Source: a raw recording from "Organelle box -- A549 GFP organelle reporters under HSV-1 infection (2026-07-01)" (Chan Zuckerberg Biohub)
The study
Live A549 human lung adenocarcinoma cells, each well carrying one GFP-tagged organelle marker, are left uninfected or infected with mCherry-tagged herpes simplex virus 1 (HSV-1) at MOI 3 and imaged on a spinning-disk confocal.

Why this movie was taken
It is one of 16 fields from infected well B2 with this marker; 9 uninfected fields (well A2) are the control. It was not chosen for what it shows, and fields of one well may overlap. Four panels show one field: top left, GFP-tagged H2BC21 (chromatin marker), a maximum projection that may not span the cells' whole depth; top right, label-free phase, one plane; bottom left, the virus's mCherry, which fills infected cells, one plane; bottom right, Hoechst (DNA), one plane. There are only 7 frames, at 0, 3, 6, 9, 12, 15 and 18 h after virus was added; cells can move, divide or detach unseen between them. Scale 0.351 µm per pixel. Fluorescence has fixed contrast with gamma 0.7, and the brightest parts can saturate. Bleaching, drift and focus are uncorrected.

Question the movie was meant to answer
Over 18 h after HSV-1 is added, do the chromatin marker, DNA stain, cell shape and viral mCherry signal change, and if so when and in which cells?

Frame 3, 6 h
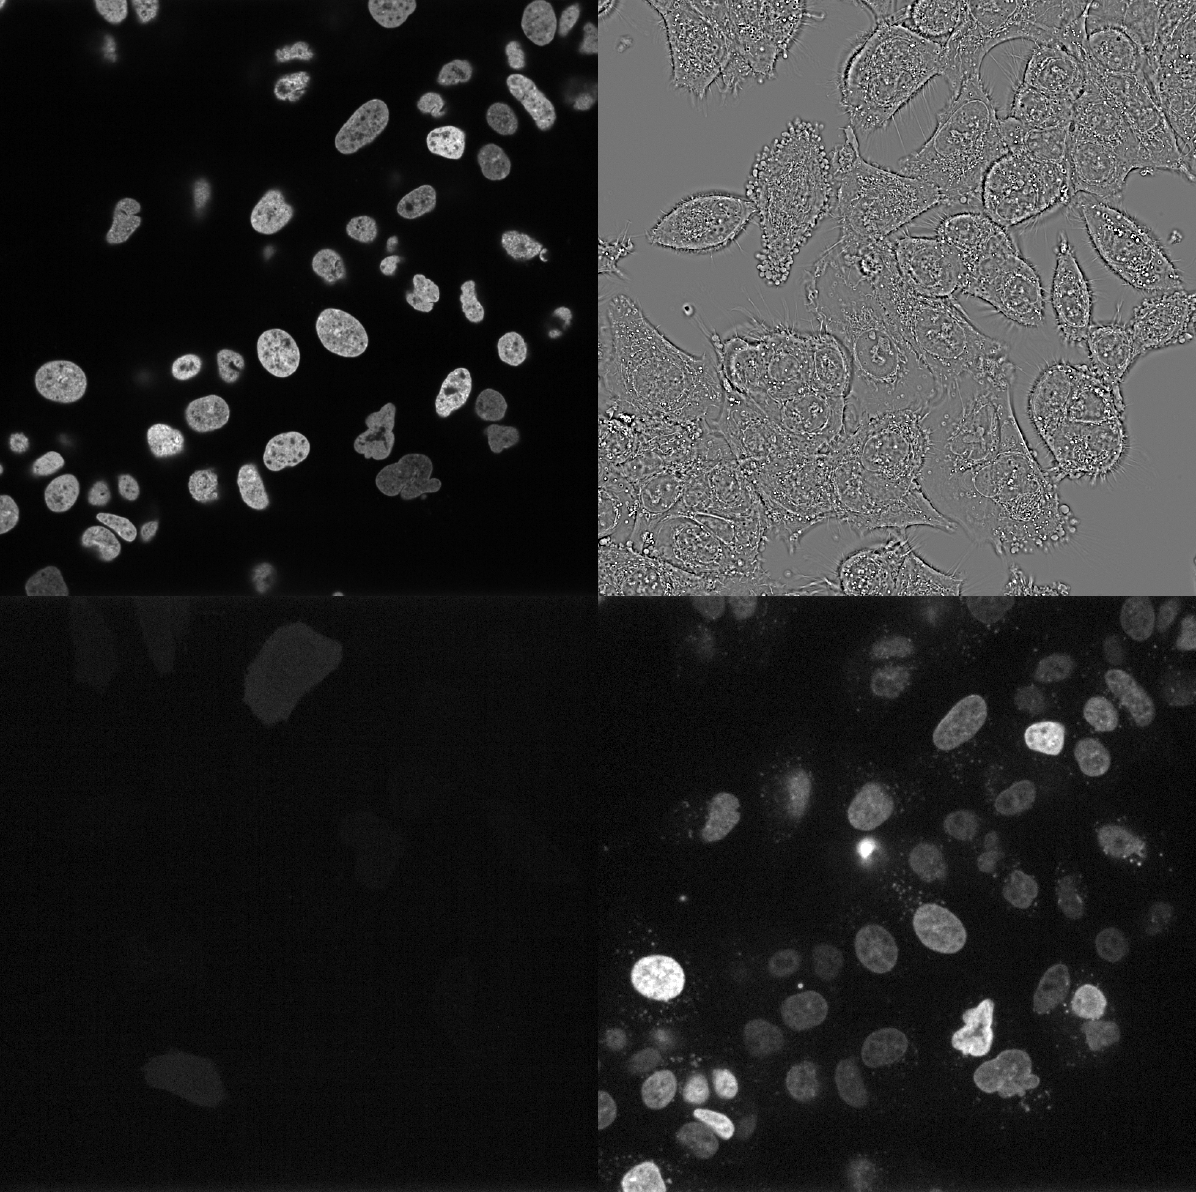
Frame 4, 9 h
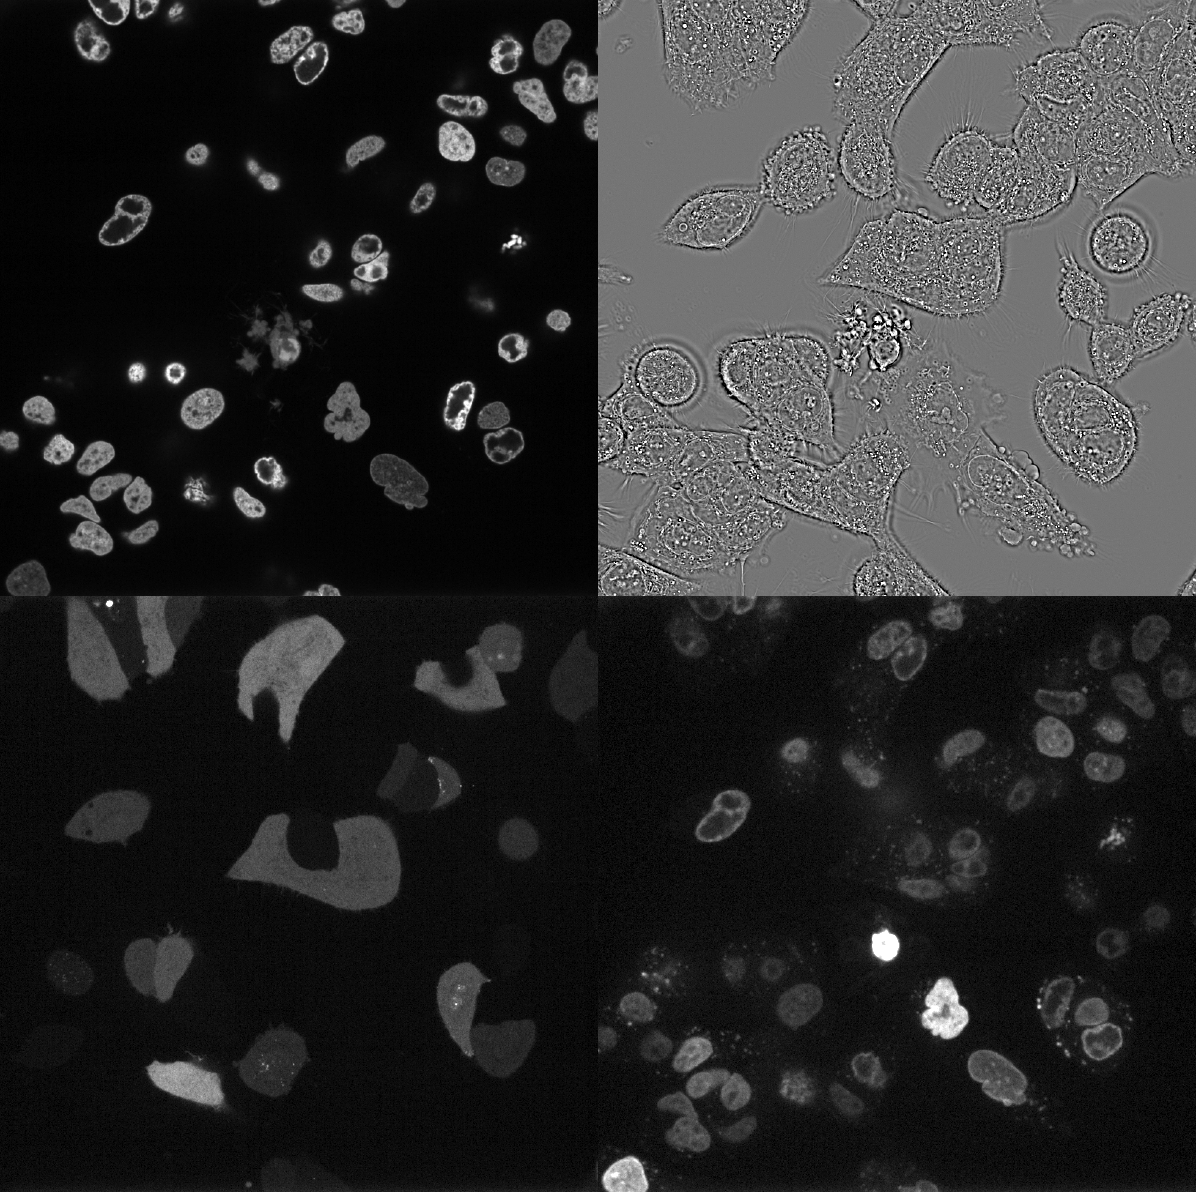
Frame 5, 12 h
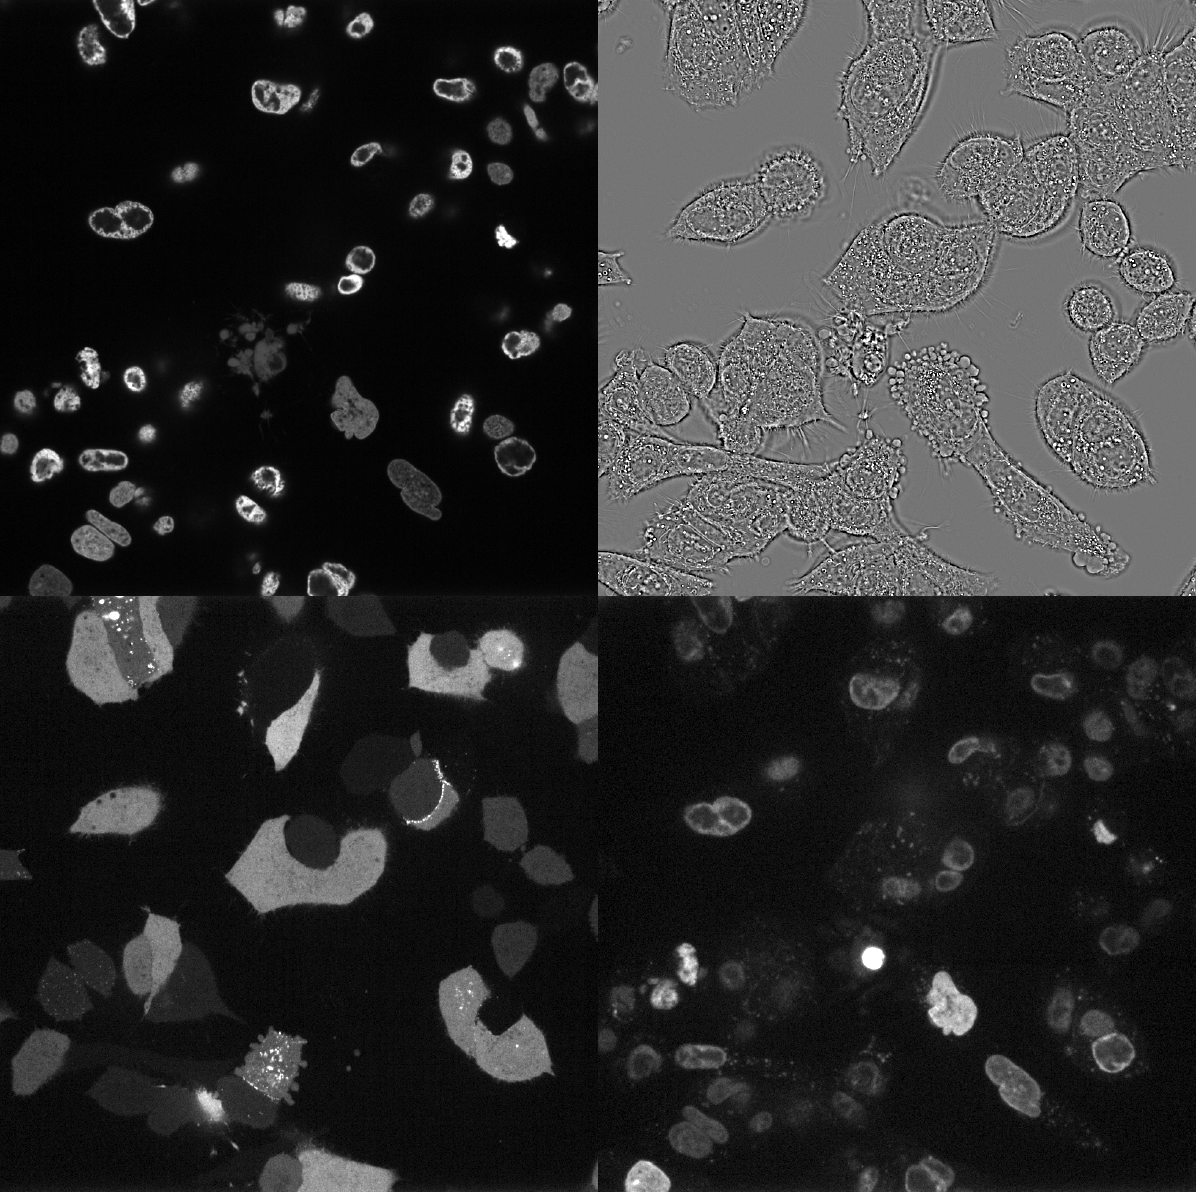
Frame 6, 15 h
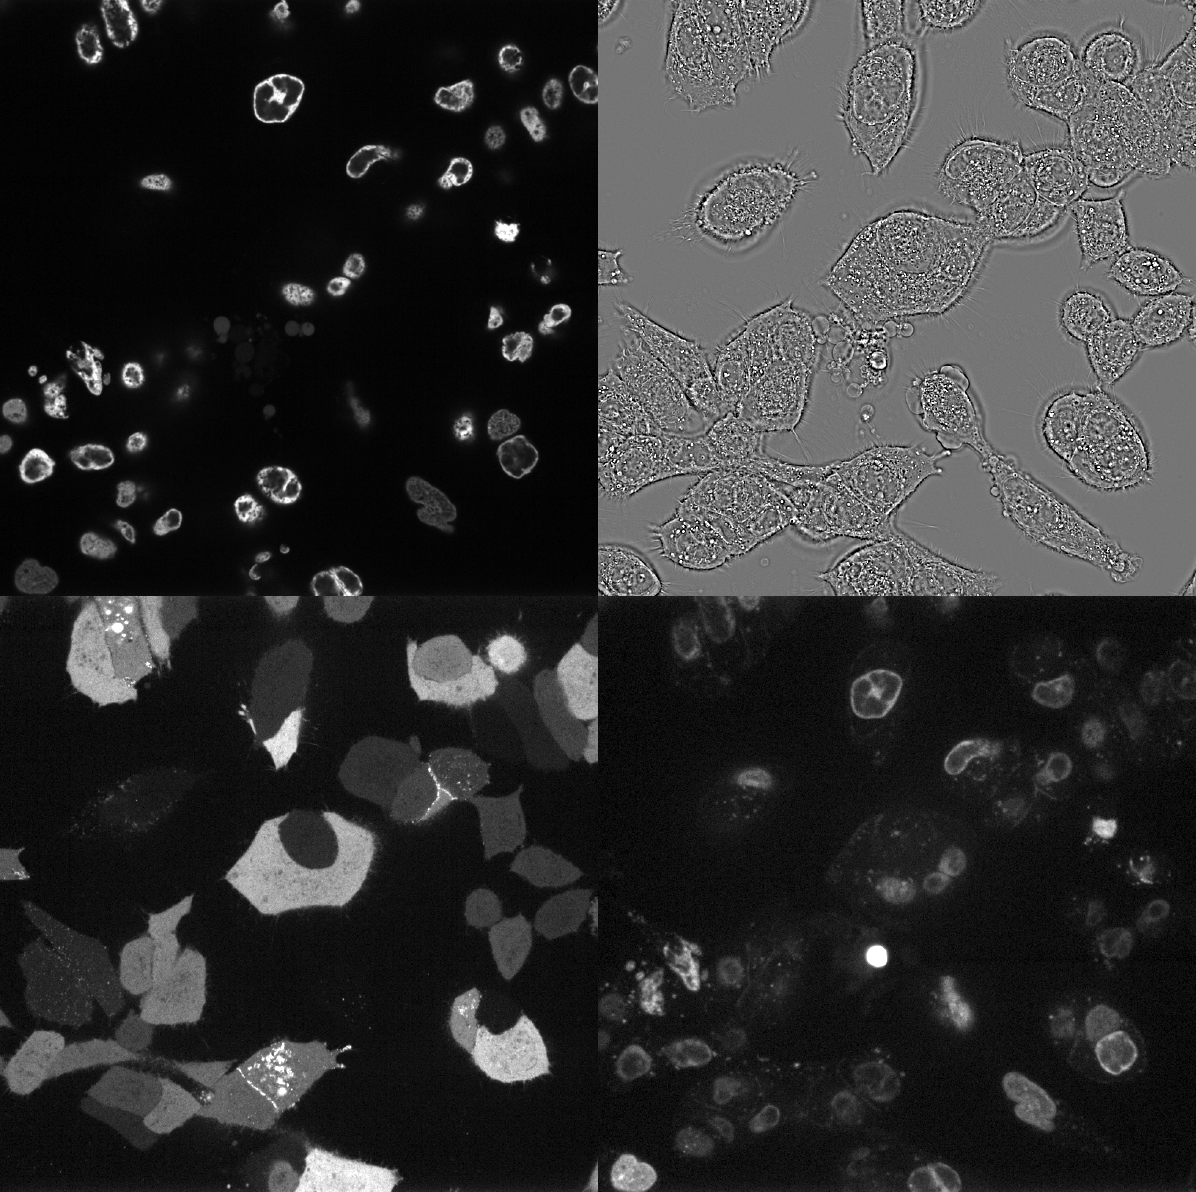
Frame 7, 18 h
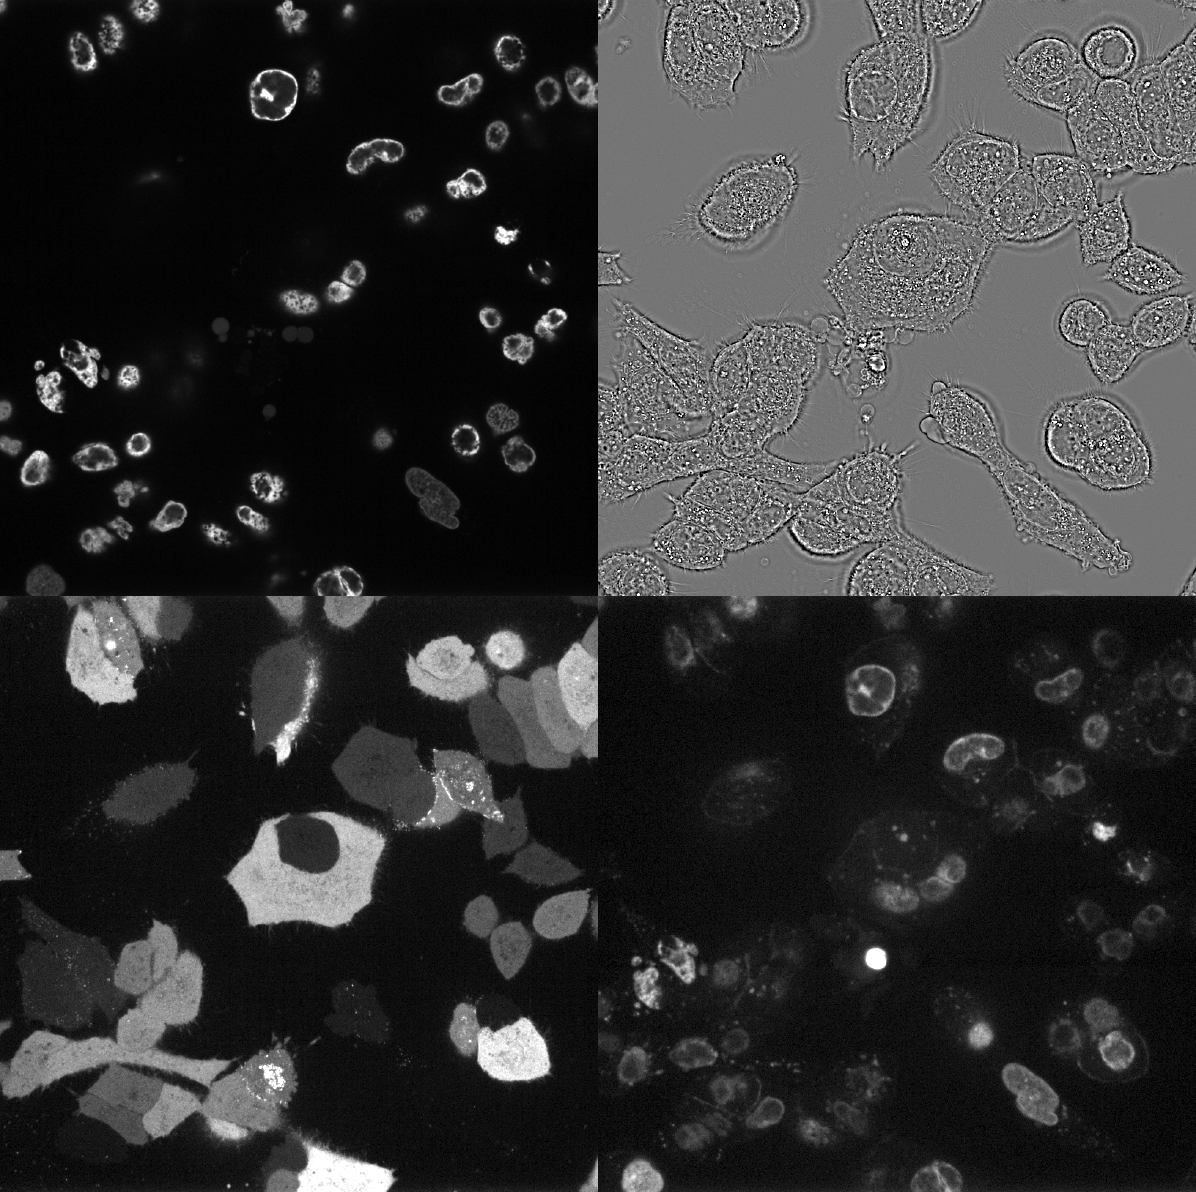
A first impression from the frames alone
Strongly expressing cells wrap around round, mCherry-poor bodies, and one nearly closes the ring. Frames: the central mCherry-bright cell is a broad crescent at 9 h. Its arms extend through 12 and 15 h until a round dark body is almost enclosed at 18 h. The upper-right and lower-right bright cells also hold round, darker bodies in bays, so the motif recurs. The notes record a nucleus in the central bay at 9 h and none in the imaged depth from 12 h. Inference: a still-adherent infected cell may engulf or grow around a rounded neighbour (entosis-like). A neighbour sitting on top, or a large vacuole, would look similar in one plane. If it is engulfment, it could carry virus between cells or clear a cell that resists expression.

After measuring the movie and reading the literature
Bright infected cells press around dim neighbours, without swallowing
In one herpes-infected culture, three bright red cells or clusters press around a dimmer neighbouring cell and one nearly closes a ring around it; all three "bodies" look like neighbouring cells, and no closed ring was found, though depth could not be tested.

The test that matters most, depth, cannot be run: mCherry is one plane. A single slice through touching or overlapping cells could make open neighbours look enclosed, and the GFP projection may cut off a high nucleus.

Within that limit the shape is real and the engulfment reading is not supported. Three bodies were examined; 0 of 3 are closed in, and 3 of 3 show evidence of being neighbouring cells.

In the central cell the enclosed share is 0.74, 0.66, 0.78 and 0.86 at 9-18 h, the same order at four thresholds and shifted centres. The bay thus loosens, then tightens, and about 51 degrees, near 10 um, remain open at 18 h; through mid-mouth the signal falls from body to background with no rim. At 6 h, before the crescent is visible, phase shows an outlined cell in that place with its own nucleus, still inside the bay at 9 h. The body's linear mCherry rises from 65 to about 195 over background 32-49, though a thin sheet of the bright cell could contribute. A dark cleft separates it from one arm at 12 h, not later. Its area grows from 292 to 357 um2.

The upper-right body goes from 0.045 to 1.09 of its encloser's brightness in nine hours: it lit up late. The lower-right body keeps its nucleus and sits in a notch formed with two bright cells.

Several results go against my reading. The central mouth does narrow over the last six hours. The central nucleus is lost from both channels from 12 h, after its GFP outline shrank from 115 to 64 um2, leaving a haze of 3-4 grey levels. And 2 of 3 wrapped bodies lack a visible nucleus, against 5 of 29 segmented cells in this field and 2 of 79 in the other three at 18 h. Raised, overlapping cells would explain this; so would dying enclosed cells.

Partial wrapping appears by eye in 3 of 3 other infected fields of the same well, with inner cells dimmer or brighter, never closed. Dependence on infection is untested, because controls lack mCherry; in phase 2 of 2 show nothing comparable.

The best account (inference, 82%) is crowded, rounding neighbours with unequal viral expression. Rounding (PMC5215335) and unequal expression (PMC12153267) in HSV-1 infection are known. Entosis should show a surrounding vacuole and crescent host nucleus (PMC10907354), neither established. Engulfment of the central cell stays at 8%, fusion around it at 7%. What makes cells wrap is untested. The archive's GFP and phase stacks could decide.

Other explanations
1) Engulfment or entosis under way in the central cell (0.08; 1 of 3 candidates). For: enclosed share 0.66 to 0.86 over 6 h, nucleus lost from view, GFP haze. Against: mouth still open at 18 h, body area rises, no vacuole around it (only a one-sided cleft at 12 h), and the two companions are plain neighbours. A growing area does not exclude an early stage.
2) Thin sheet of the bright cell over or under the body (a form of the best explanation). For: near-constant ratio 0.08-0.12. Against: signal reaches the body's free edge, cleft at 12 h. The lower-right ratio of 0.03 suggests haze alone is too small, but geometry differs. Not separable in one plane.
3) Large vacuole (0.02). Against: granular phase texture, nucleus at 6-9 h.
4) Crescent formed by fusion of cells on both sides of the body (0.07). For: faint mCherry lies only on the right side at 6 h, crescent spans both sides at 9 h with several nuclei. Against: 3-h spacing prevents following the nuclei.
5) Display or imaging artefact creating the whole shape (<0.01): the outline agrees in mCherry and phase. A single-plane illusion of enclosure is not in this item; it is the best explanation.

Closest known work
Nearest opened: PMC5215335 (keyword passages). HSV-1-infected cells round up, faster without pUL7-pUL51, which helps keep focal adhesions. Same: rounding in HSV-1 infection. Differs: HFF-Tert and other cells, no wrapping of neighbours.
PMC12153267 (keyword passages): states that HSV-1 infection differs greatly between single cells. Same: bright beside dim cells. Differs: sorted populations, no shape.
PMC10907354 (keyword passages): entosis review; large vacuole around the inner cell, crescent nucleus in the outer; neither is established here.
PMC5505699 (keyword passages): adherent cells can host entosis of rounded dividing neighbours; no virus.
PMC5671993 (abstract only): onset of HSV-1 gene expression varies by over 3 h between cells.
PMC6695441 (abstract only): non-professional phagocytosis by tissue cells.
No HSV-1 cell-in-cell paper turned up, which is not proof of absence. Left as new: only the shape in this one culture, which I judge ordinary.

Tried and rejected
Watershed of mCherry to count wrapped cells: recovers the central and upper-right cases, but many small hits are fragments or nuclei (e.g. the 1.0 hit in B_2_1 is a speckled region inside a cell), it misses a clear case in B_2_1 and breaks up the central body at 9 h; no rate is claimed. Radial GFP peak around the upper-right body was captured by the bright cell's nucleus at 15-18 h; not used. Field counts of GFP objects (main 51 to 42, B_2_1 43 to 43, B_2_9 35 to 41, controls 31 to 50 and 32 to 62) mix division, detachment and depth and do not explain the lost nucleus. Cells without a GFP nucleus rest on the same imperfect outlines; some hits are split cells, so the comparison with wrapped bodies is rough, and 3 bodies are too few for a statistic.

